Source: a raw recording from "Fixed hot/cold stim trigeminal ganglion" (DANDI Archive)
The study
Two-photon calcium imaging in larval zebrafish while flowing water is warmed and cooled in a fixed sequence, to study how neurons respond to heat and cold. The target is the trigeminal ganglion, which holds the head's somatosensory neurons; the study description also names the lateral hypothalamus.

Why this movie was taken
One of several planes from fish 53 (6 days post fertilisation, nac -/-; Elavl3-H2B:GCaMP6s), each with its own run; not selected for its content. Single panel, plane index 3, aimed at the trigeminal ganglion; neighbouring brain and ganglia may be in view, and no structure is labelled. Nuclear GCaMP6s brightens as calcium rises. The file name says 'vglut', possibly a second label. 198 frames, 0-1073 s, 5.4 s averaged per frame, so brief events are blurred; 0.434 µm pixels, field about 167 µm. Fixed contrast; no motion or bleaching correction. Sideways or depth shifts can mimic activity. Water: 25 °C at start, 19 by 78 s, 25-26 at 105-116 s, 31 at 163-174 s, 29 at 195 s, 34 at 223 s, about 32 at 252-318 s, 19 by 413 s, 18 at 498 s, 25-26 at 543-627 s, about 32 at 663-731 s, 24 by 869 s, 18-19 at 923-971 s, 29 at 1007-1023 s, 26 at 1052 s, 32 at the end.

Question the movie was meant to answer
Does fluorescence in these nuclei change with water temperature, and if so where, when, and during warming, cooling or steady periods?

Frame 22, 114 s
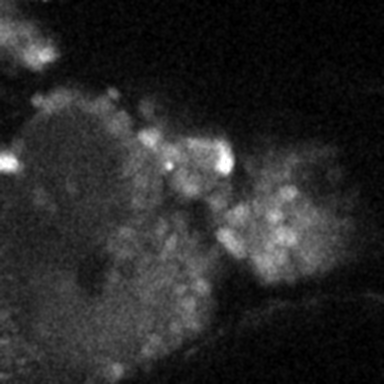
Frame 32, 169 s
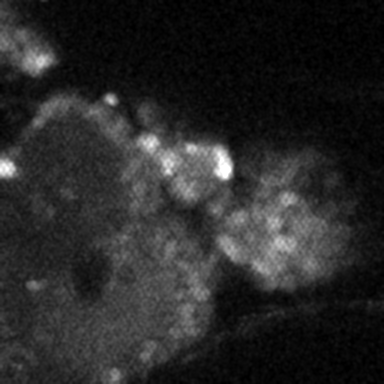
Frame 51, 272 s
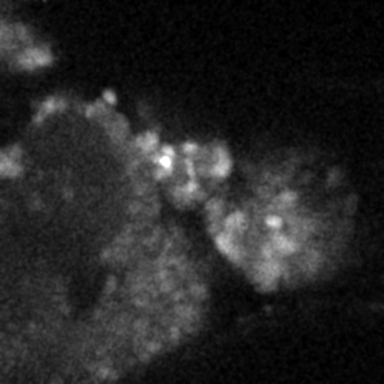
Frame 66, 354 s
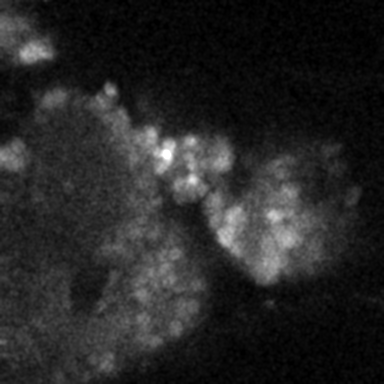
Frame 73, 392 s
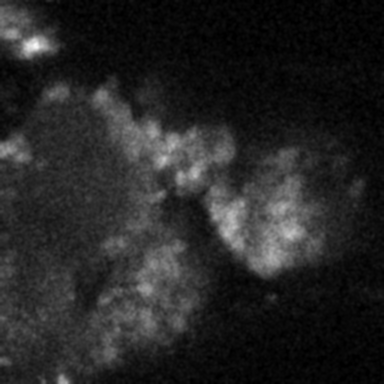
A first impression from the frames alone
A chain neuron flares in all three coolings near 19-21 °C and then fades while the cold persists. The nucleus becomes one of the brightest objects in the field at 60 s, 425 s and 915 s, at the same place relative to the chain, with the water near 21, 19 and 20 °C. It had faded by 436 s and 948 s although the water was still at 18-19 °C. One occurrence per cold excursion makes chance unlikely, and neighbouring nuclei do not flare with it. Firing needs both a falling temperature and a low one, or is an adapting cold response. The earlier flare at 338-343 s (29-30 °C) has no clear match in the next cooling from warmth, so it may come from spontaneous firing or an adjacent cell, and pure rate sensitivity is less secure than the notes imply. Inference: an adapting cold receptor or a neuron driven by one.

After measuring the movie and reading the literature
One nucleus flares only during or after cooling
One nucleus near the brain of a young zebrafish lit up five times in 18 minutes, each time while the water was being cooled or a few seconds afterwards, and it was dark again while the water stayed cold.

In 3 of 3 deep coolings one nucleus, where the chain of cells meets the brain, flares, and in the 2 that are followed by a long cold hold it fades while the cold persists. Registered traces confirm this: excesses of up to 14, 7 and 13 residual SDs at 60-82, 419-430 and 899-926 s [8, 12]. The signal survives every variant of the focus and position model I tried [32], and frames with the most similar surroundings show a dim nucleus [12]. Immediate neighbours do not share the flares [11, 23].

The flare at 338-343 s comes from the same site, within about 0.7 µm [23], not from an adjacent in-plane cell. A fifth event at 806 s is one frame long and marginal [32]. A nucleus stacked in depth remains possible for both.

These events break the proposed rule. Two of five flares come at 25.9-30 °C, one crosses threshold 6 s after the ramp ends, and the cell is silent through about 50 s of the fastest cooling [12]. Of eight cooling epochs, four, all short, gave no flare [31]. What remains is a looser link: 5 of 5 flares fall in cooling or within 11 s of it (p = 0.02), and none of 96 frames away from cooling flares [31, 33]. The strictest test, onset inside the ramp, gives 4 of 5 and p = 0.06, or 3 of 4 and p = 0.10 without the marginal event [33]. One cell in one run cannot settle it. No constant-temperature control or tail record exists, so chance bursts and struggling stay open. Whether the fade is adaptation, the end of a burst or the end of the ramp is undecided; the cell's identity is unknown.

Similar fading nuclei turn up in 2 of 5 other movies, one in plane 2 of this fish and two in fish 79, and in none of the other three [30]. Time-shifted sham windows gave 2 such hits in 54 surveys, against 4 in 6 with the true windows, including this nucleus [31]. Sustained responses to cold were commoner [30].

The movie averages 13 raw frames over 5.4 s, uses a slow nuclear indicator and clips the brightest frames. Averaging can hide short bursts and blur onset by a frame or two, which matters for the 419 s flare; it would not create flares at one site in one nucleus. Smoothing could merge two nuclei stacked in depth.

The record gives only the aim [2], and no source paper was found. The nearest paper opened describes transient, bursting, adapting responses of mouse cold-sensitive terminals [28]; mouse skin fibres also divide into adapting and sustained types [29]. This is most likely a zebrafish case of a known kind. Repeated ramps at several speeds, a constant-temperature run and tail recording would test it.

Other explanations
1. Depth or sideways drift. Against: focus-matched frames are dim [12]; strong flares survive 12 model variants [32]; frame-to-frame displacement at flares is 0.22-1.03 px, median 0.41 [31]. For: several steps exceed the median, the largest (1.03 px) at the marginal 806 s event; NCC is low (0.927-0.937) at 419-425 s [31]. About 0.05 for the whole set, about 0.3 for the 806 s event alone.

2. Spontaneous bursts coinciding with cooling. For: p = 0.06-0.10 in the strict onset test, 4 of 8 epochs silent, no constant-temperature control [31, 33]. Against: zero flares in 96 frames away from cooling [31], p = 0.02 when 11 s is allowed [33], similar cells in another plane and fish [30]. About 0.15.

3. A second nucleus above or below produced the warm flares (338, 806 s). Against: centres within 0.7 µm [23]. For: focus differs between warm and cold. About 0.15.

4. Activity follows struggling evoked by cooling. No tail record; not excluded. About 0.15, compatible with a link to cooling.

5. The fade is the end of the ramp (rate signal) rather than adaptation. The third flare falls at 920 s before the ramp ends [12, 23], favouring adaptation or a burst ending; the second peaks after the ramp, favouring thermal lag or a cold threshold. Undecided.

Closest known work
PMC4591370 (opened, passages read [28]) is nearest: cold-sensitive nerve terminals raise firing, often in bursts, as temperature falls, then adapt to a static level and go silent on rewarming; modelled with TRPM8 desensitisation. Same: transient response to cooling that declines in steady cold. Differs: mouse cornea, electrical recording, tonic activity at rest. Left as new: a larval zebrafish nucleus with that time course, and its silence through most of the fastest ramp.

PMC5492152 (opened, passages read [29]): mouse skin cold fibres differ in how far they adapt; TRPM8-negative fibres adapt more. Same: adapting against sustained types. Differs: mouse skin nerve, stronger cold.

PMC1087877 (opening only, not opened [21, 25]): review of TRPM8/TRPA1 in cold sensing.

PMC10624821 (opening only, not opened [18]): fly thermosensory ON transients, independent of direction, unlike this cell.

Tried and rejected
Drift as the cause (matched frames, drift regression, 12 variants) [12, 32]. Duplicate frames and broad saturation [8]. An adjacent in-plane cell for the 338 s flare [23]. A flare at 1045 s: a bump in the raw trace [11] that the drift model explains (z 0.7-0.9) [31, 32]. The strict 'falling AND low' rule [12, 23]. Finding the same cell in planes 0, 2, 5 [17]; the nearest plane-2 nucleus (123,159) flared clearly only in the first two coolings [23]. My earlier count of six cooling epochs was wrong: there are eight [31].

